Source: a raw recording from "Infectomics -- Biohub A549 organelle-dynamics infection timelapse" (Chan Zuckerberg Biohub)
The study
Live A549 human lung adenocarcinoma cells carrying fluorescent reporters were imaged over time on Mantis, a correlative label-free and light-sheet microscope, under three conditions: uninfected, dengue virus (MOI 5) and Zika virus (MOI 5). Each was filmed in 81 fields of one well.

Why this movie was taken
It is one field of the Zika well, B4, from a systematic collection; nobody chose it for what it shows, and it may be uneventful. Left panel: fluorescence, green = CAAX-mScarlet (plasma membrane), magenta = H2B-IFP (nucleus). Right panel: label-free phase of the same field, one plane. No channel reports which cells are infected. There are 11 frames, 120 min apart, from 5 h to 25 h after infection (taking the archive's 'hours post perturbation' as the first frame), so virus was added before filming; 0.260 µm per pixel. Fluorescence is a projection that may not span the cells' whole depth, at fixed contrast with gamma 0.7; the brightest parts can saturate. Bleaching, drift and focus are uncorrected. Fields of one well can overlap, so they are not independent replicates.

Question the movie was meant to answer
How, if at all, do cell shape, plasma membrane, nuclei and cell number change over this period in a Zika-exposed well?

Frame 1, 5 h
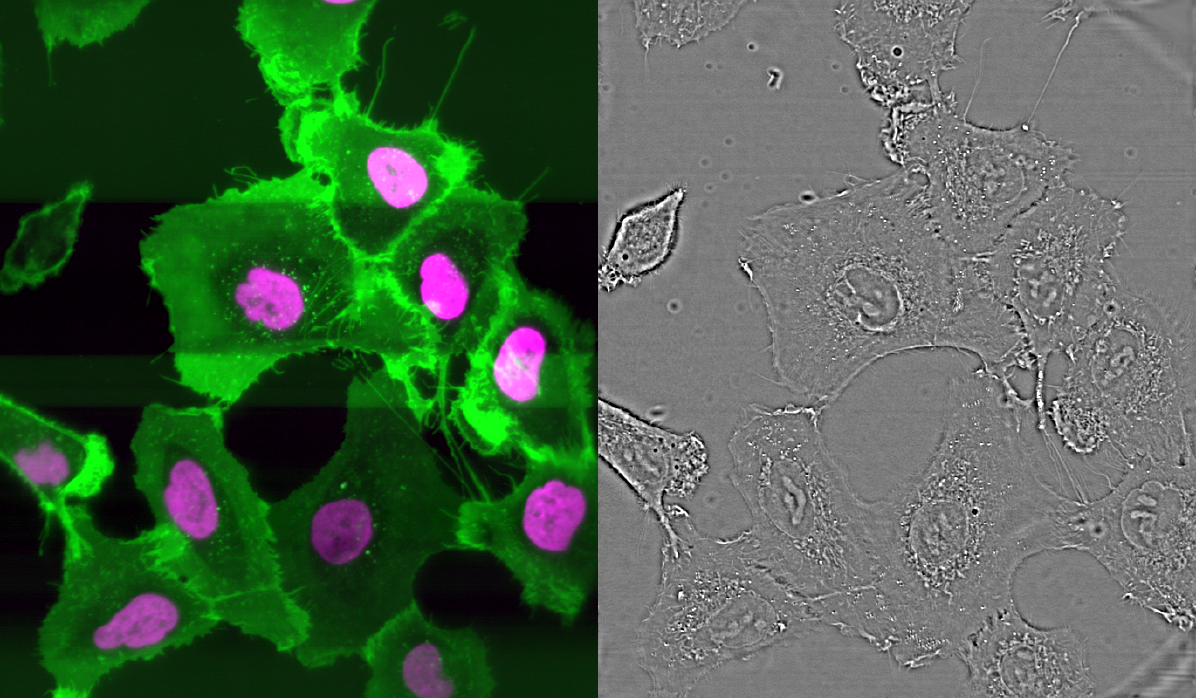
A549 cells are flat, motile lung epithelial cancer cells. CAAX-mScarlet, anchored by a lipid tail, outlines their plasma membrane and some internal membranes, while H2B-IFP marks chromatin. In other work, Zika virus enters by endocytosis and replicates on remodelled ER in the cytoplasm, with cell damage and death usually following many hours later. The experiment asks whether that hidden programme shows up in cell shape, membrane, nuclei or cell number, although no reporter says which cells are infected.

At 5 h the cells form a loose, subconfluent patch, mostly well spread and adherent, with about eleven H2B-positive nuclei in view, some cut by the field edge. Their borders bristle with short protrusions, and long thin fibres, probably retraction fibres or filopodia, suggest active adhesion and movement. Membrane piles up in ruffles and overlaps at cell contacts. CAAX puncta around the nucleus of the largest cell are probably endosomes or Golgi-derived vesicles. Its nucleus is lobed, but lobing is common in A549 and does not imply infection. Phase shows nucleoli and perinuclear granules, and no nucleus looks mitotic or fragmented. One small, refractile, spindle-shaped cell lacks visible H2B and may be poorly attached, dying or a weak expresser. Abrupt horizontal brightness steps cross cells and background alike, so they are not membrane differences.

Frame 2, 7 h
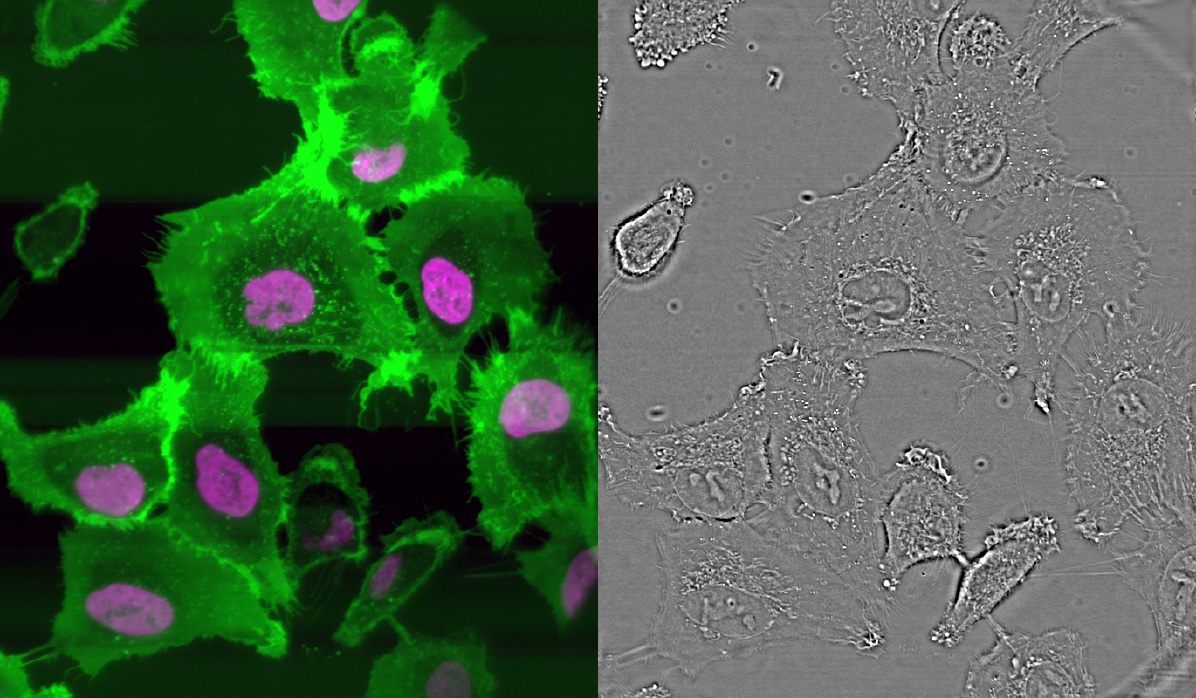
One cell has probably completed division, showing that at least some cells in this Zika-exposed well can still cycle. The broad, weakly CAAX-labelled cell in the lower centre is gone, and two small, compact cells with similarly weak membrane signal and small nuclei touch in its place. Mitosis and cytokinesis fit within two hours, but neither was captured, so retraction with arrival of another cell remains possible. Their rounded shape and ruffled edges suit daughters that are starting to respread.

Elsewhere the epithelial cells keep remodelling contacts. A cell from the field edge has moved inward and formed a membrane-rich seam with its neighbour, while the largest cell and its right-hand neighbour are separating, leaving gaps spanned by membrane bridges. The largest cell's CAAX vesicles are more numerous and elongated, probably reflecting endosomal traffic; this is not specific to infection. The upper cell's crescent of H2B is probably incomplete depth sampling, since phase shows an intact oval nucleus.

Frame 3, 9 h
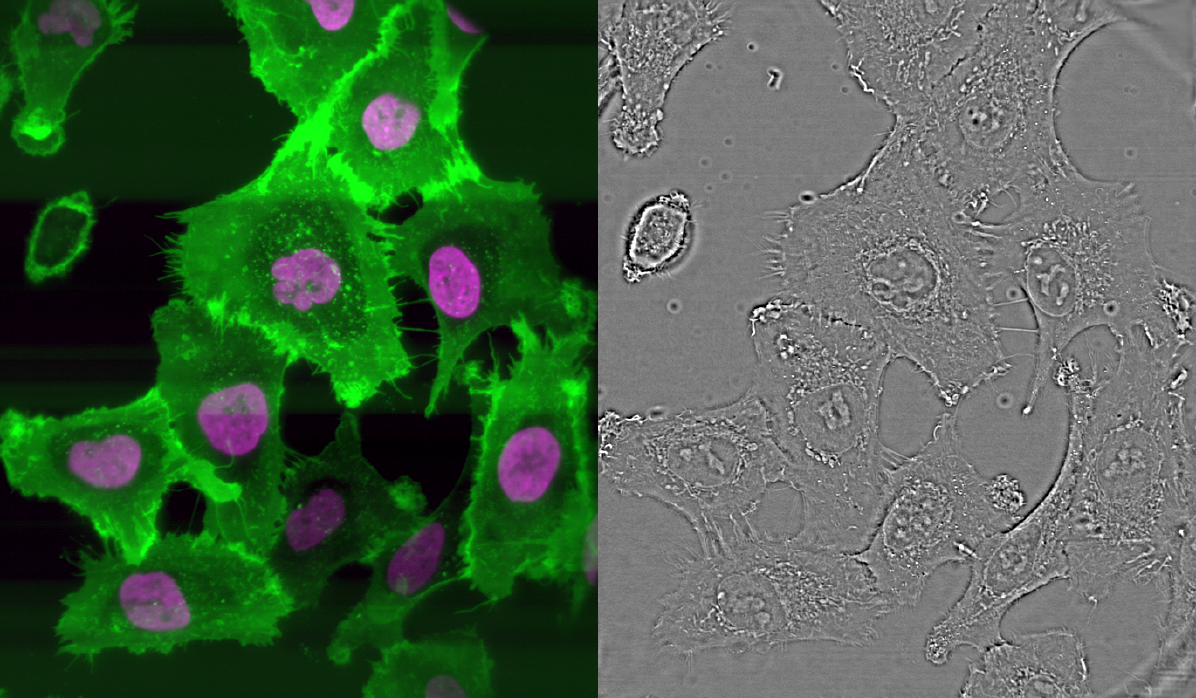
The two presumed daughters are now respreading as interphase cells, which strengthens the case for a division before 7 h. Both have flattened, and their nuclei have enlarged into smooth ovals, as expected when chromatin decondenses and the nucleus regrows in G1. One extends a pointed process toward the largest cell, while the other stretches alongside its right-hand neighbour. A ruffled membrane lobe remains beside the first, probably an unstable protrusion.

The older cells are loosening contacts as they move. The largest cell and its right-hand neighbour are now joined mainly by thin fibres, and that neighbour has drawn its lower edge into a tapering tail, consistent with actomyosin-driven retraction. The lower-left seam has also partly opened. The largest cell's CAAX vesicles are rounder and less elongated, so their earlier shape was transient.

The upper cell's H2B now fills a round nucleus, supporting incomplete sampling at 7 h. The isolated refractile cell has shortened into an oval but persists, still without visible H2B; no cell is clearly dying.

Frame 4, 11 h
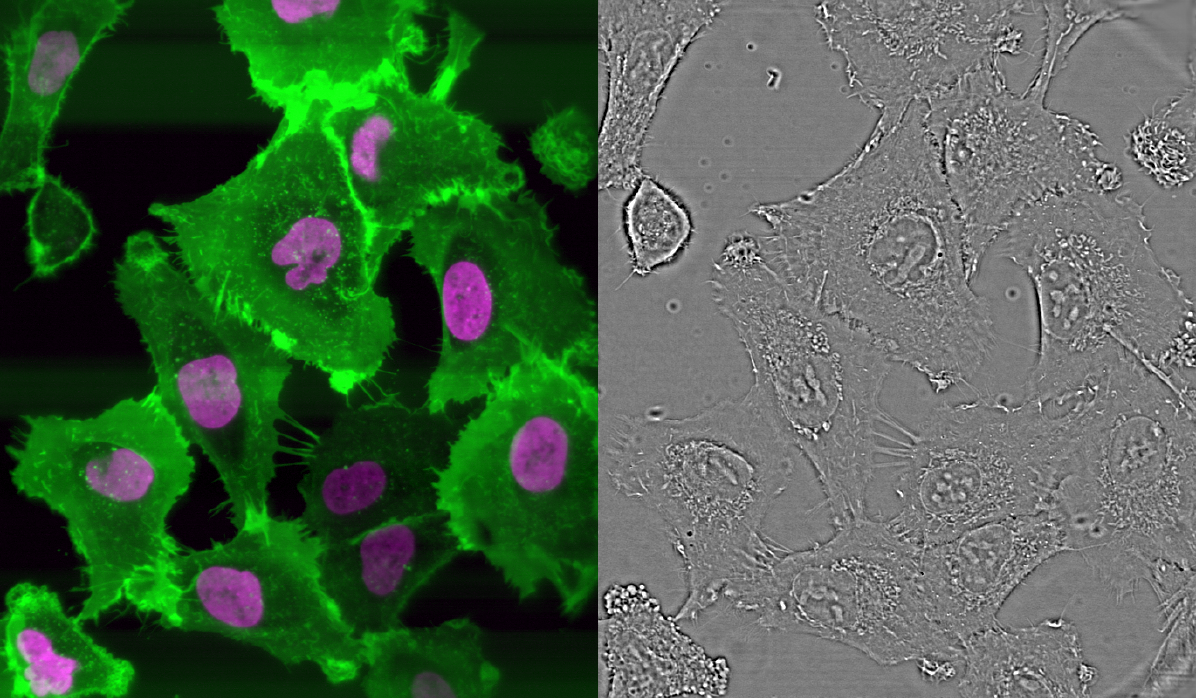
The sheet is still being remodelled by crawling and spreading, with no shared injury response visible. The largest cell and the upper cell now meet along a continuous, membrane-rich seam, probably overlapping lamellae. The largest cell's right-hand neighbour has lost its tapering tail and put out a broad lower edge, so that retraction was part of a motility cycle. The presumed daughters have spread further and touch, while the cell to their left has elongated, leaving parallel fibres stretched toward one of them.

The largest cell's nucleus has a deeper cleft, perhaps from cytoskeletal forces or rotation, and its CAAX vesicles look finer and fainter. The upper cell's H2B is again a crescent, probably incomplete sampling.

A cell entering at the lower left has bright, irregular H2B and rounded blebs along its edge. This could mean stress, early death or recent division; infection cannot be assigned. The refractile cell has become pointed and touches the upper-left cell's tail, suggesting that it can still adhere.

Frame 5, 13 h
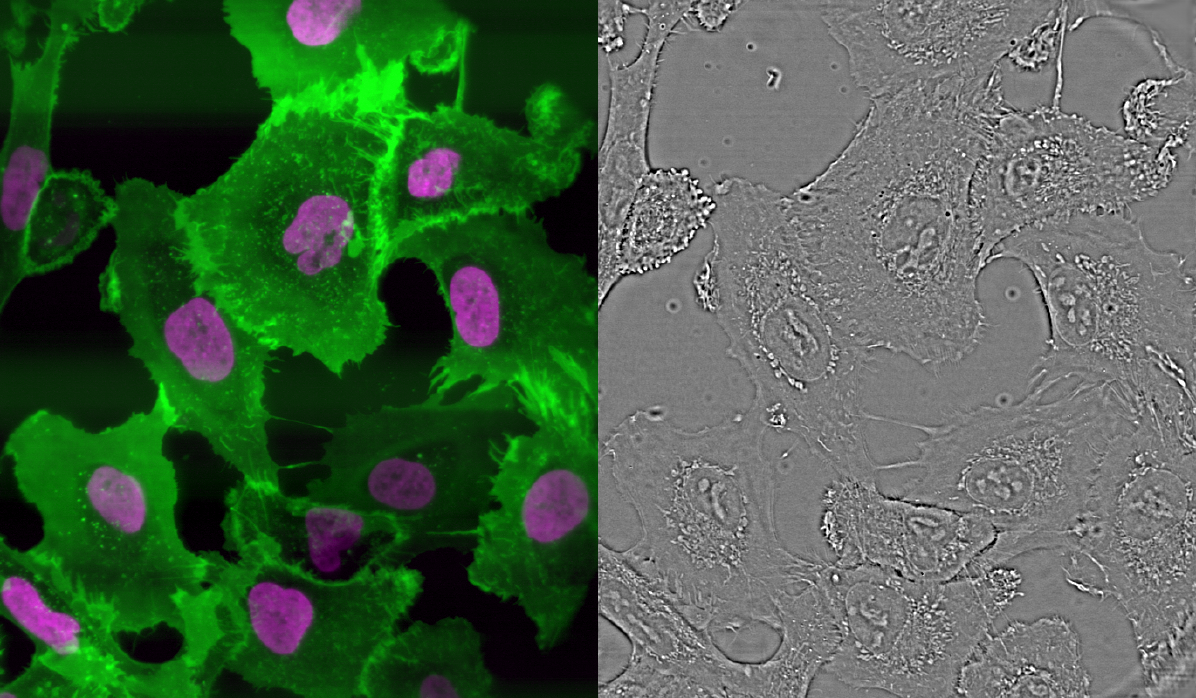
The lower-left cell has recovered its adhesion rather than died, which weakens my 11 h suggestion of early death. Its marginal blebs are gone, it has flattened against its neighbour, and its nucleus is a smooth, elongated body, still bright for H2B. Blebs form where the membrane lifts off the actin cortex, so their loss suggests the cortex has reattached; recent division or blebbing motility would fit.

One presumed daughter has crawled away from its sister's right-hand neighbour into the gap below the elongated cell. A ruffled edge leads and fine fibres trail behind, while its nucleus has become wedge-shaped, probably squeezed as the cell narrowed between its neighbours.

The upper cell's body and nucleus have shifted away from the largest cell, leaving a fringed seam that suggests their contact is under tension. The refractile cell has become broader, with a ruffled or blebbed margin, so it is still active; H2B is at most faint. No cell has visibly died, and no Zika-specific change can be identified.

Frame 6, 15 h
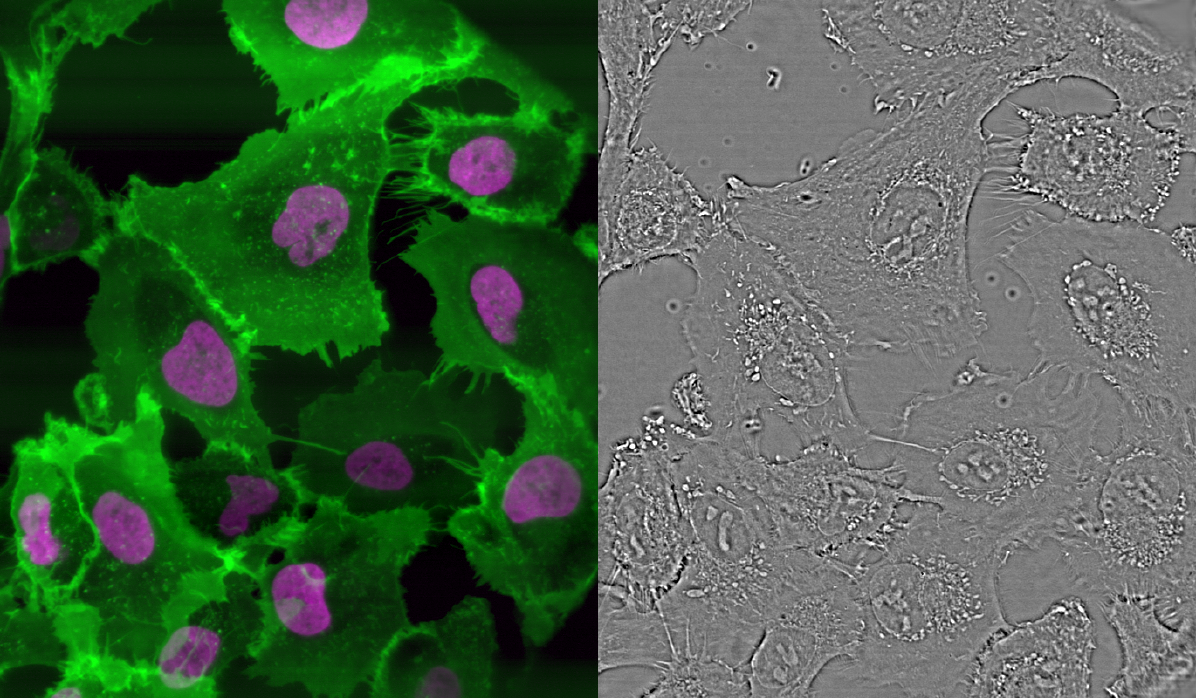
The cells are pulling one contact apart while crowding together elsewhere, so migration still dominates. The largest cell and its upper-right neighbour have lost their broad, membrane-rich seam, and that neighbour has retracted, leaving parallel retraction fibres across the gap. The largest cell's facing edge is now smooth and concave, suggesting a tensed actin cable between adhesions, while its opposite side has extended toward the refractile cell. Larger CAAX clusters above its nucleus are probably endosomal membrane and say nothing specific about infection.

The refractile cell has flattened, with a calmer margin, an apparent phase nucleus and faint H2B. It is therefore more likely a weak expresser than the dying cell I considered at 5 h.

The migrating daughter has moved farther from its sister, and its nucleus is now notched, probably by squeezing beneath or between neighbours. Additional nuclei appear at the lower left; immigration is likely, though an uncaptured division remains possible. No cell has visibly died.

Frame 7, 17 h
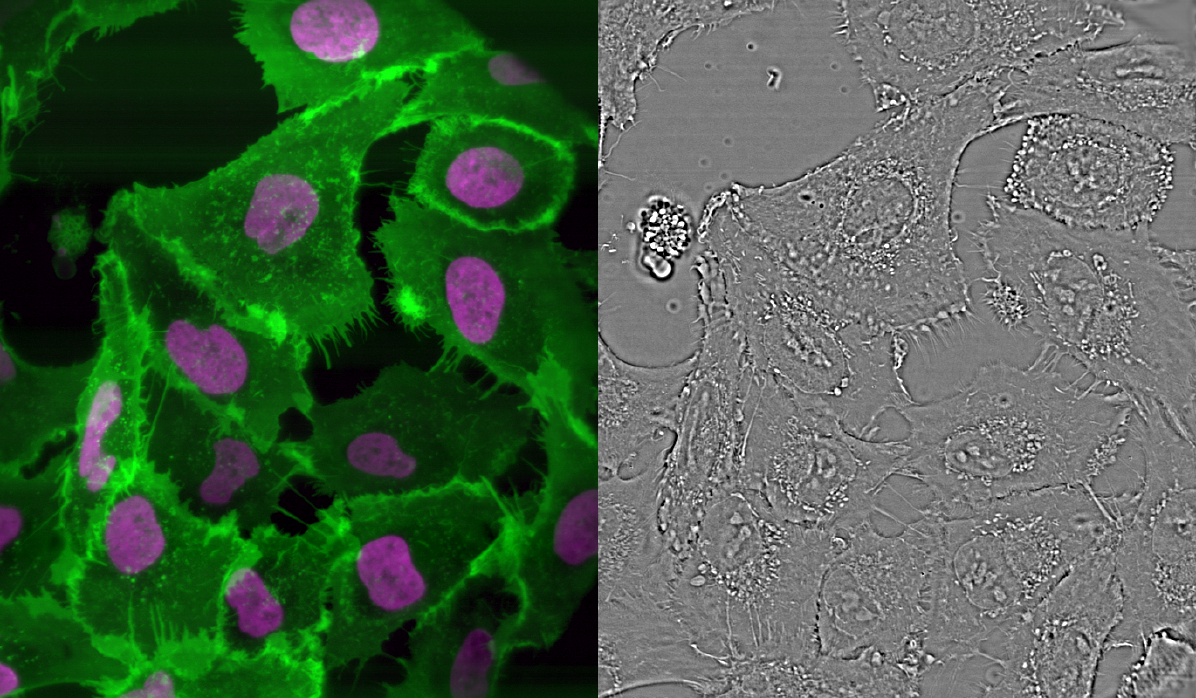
A cell has probably died, the first likely death in this field. The weakly labelled, formerly refractile cell, flattened at 15 h, is gone from beside the largest cell. Near its place lies a detached, granular, highly refractile body with a smooth bleb, weak CAAX and almost no H2B. If this is the same cell, my 15 h reading of a merely weak expresser was too reassuring. Apoptosis or lysis could produce this, but debris drifting in while the cell crawled away cannot be excluded, nor can Zika be assigned as the cause.

The neighbours still migrate. The bright-H2B cell from the lower left has squeezed upward beside the elongated cell, and its nucleus is now stretched and constricted, probably by confinement. The migrating daughter has spread into the gap, keeping its notched nucleus. The largest cell's lower edge has withdrawn, leaving retraction fibres, and its nucleus looks rounder. Its upper-right neighbour has become compact, with an intact oval nucleus, so contraction is as plausible as approaching mitosis.

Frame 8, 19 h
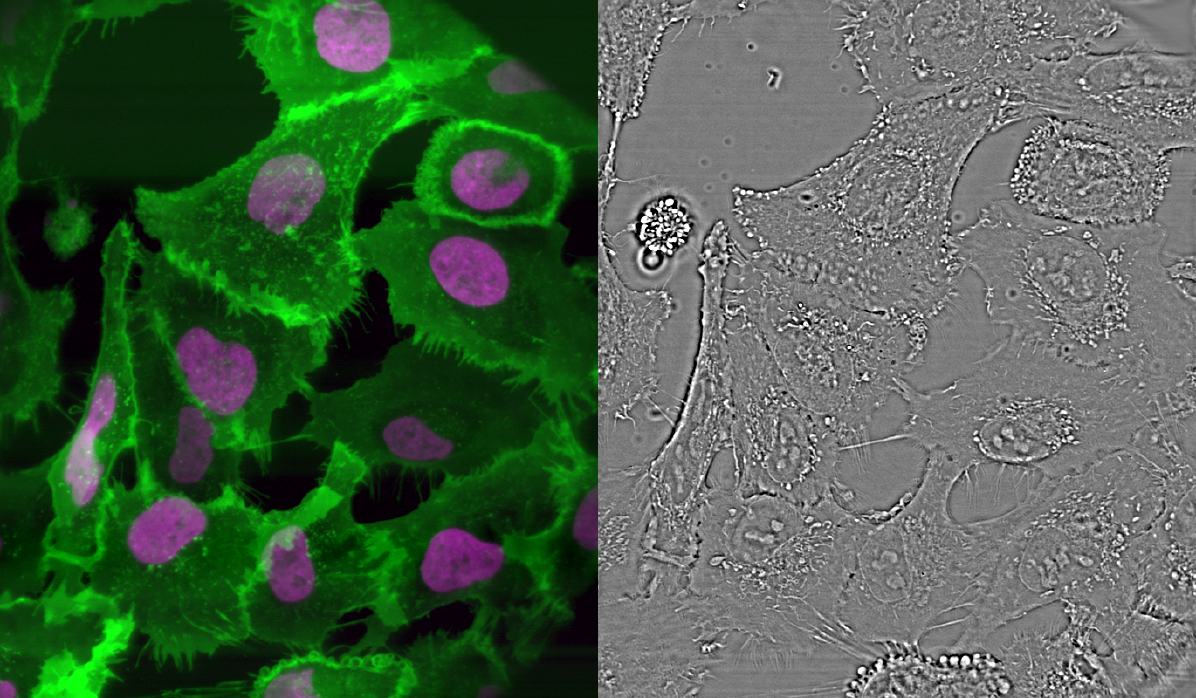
The cells are still exchanging contacts by crawling and protruding, and no wave of death accompanies it. The bright-H2B cell has narrowed into a spindle and its tip has separated from the largest cell. Its nucleus remains stretched around a waist even though a gap has opened on one side, so the cell's own narrowing probably deforms it as much as crowding does. The migrating daughter has moved farther from its sister: their nuclei are now about 58 µm apart, against 39 µm at 17 h, with a fibre left across the widened gap. Its nucleus has become a longer, partly smoothed body, which suggests reversible deformation rather than fragmentation. Below that gap, a neighbour has pushed out a membrane-rich lobe.

The largest cell's right-hand neighbour has spread until its lamella touches that cell's edge, although a gap remains below the contact. The compact cell above stays contracted without dividing, making mitosis less likely. Its nucleus has an H2B-poor dent, which could be incomplete sampling or a real hollow; an uninfected nucleus in another well shows the same crescent at 17 and 19 h. A cell at the lower edge now has a beaded, blebbed margin, a nonspecific sign of contraction or stress.

The detached refractile body has not respread, supporting death, though not Zika as its cause.

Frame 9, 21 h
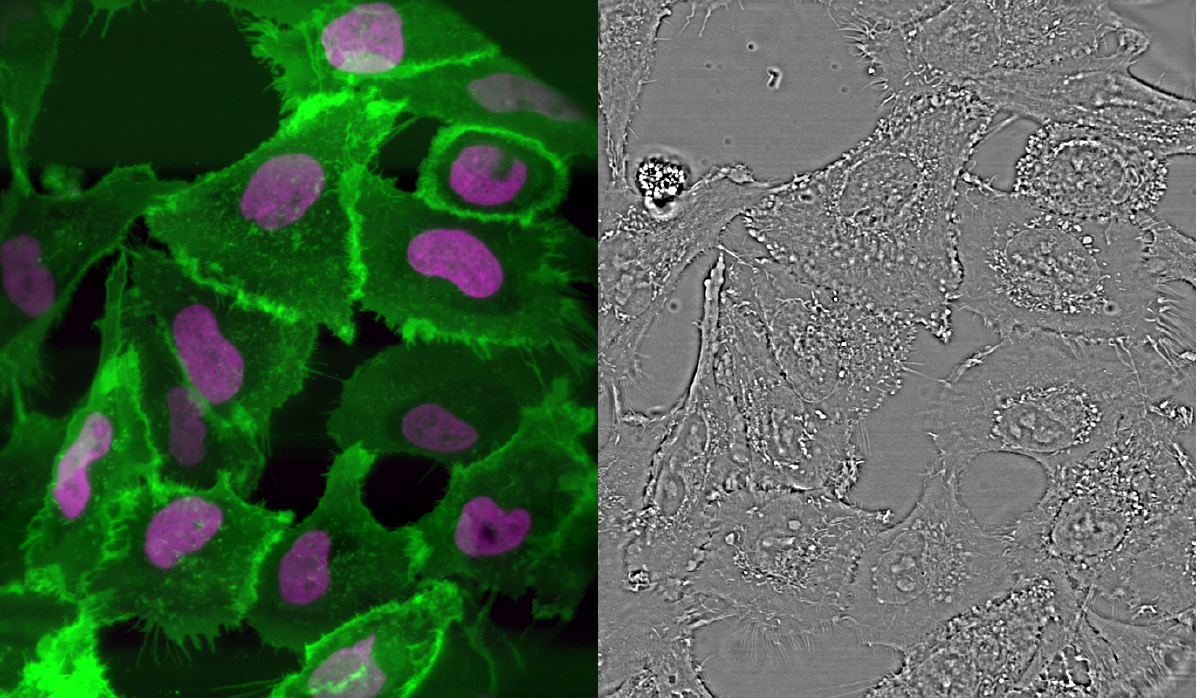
The cells are re-forming contacts by crawling, but the first large vacuoles now appear in a cell at the field's edge. In phase, a cell at the lower edge contains clear, sharply bounded compartments, and narrow oval profiles lie beside the compact cell's nucleus. These could be swollen ER, endosomes or macropinosomes, and no marker separates them.

The largest cell and its right-hand neighbour share a membrane-rich seam, while a cell from the left has extended past the detached body to reach the largest cell's tip. The presumed daughters have lost their connecting fibre, and the facing edge of one has retracted into a smooth curve. Below them, the lobed cell has stretched its protrusion up to that daughter, enclosing a gap. The blebbed cell at the lower edge has spread, with a ruffled margin, so its blebs have gone for now, although its cytoplasm is still granular. The bright-H2B cell has spread sideways from its spindle, though its nucleus stays bent.

At the lower right, a nucleus is now deeply cleft beside granular cytoplasm, and the compact cell's nucleus keeps its notch. Perinuclear organelles could press into either nucleus, and in other work Zika builds its replication factory beside the nucleus (PMC5915449). An uninfected nucleus in another well had a similar notch and is round again at this time, so the shape is not specific to infection. No new death is visible.

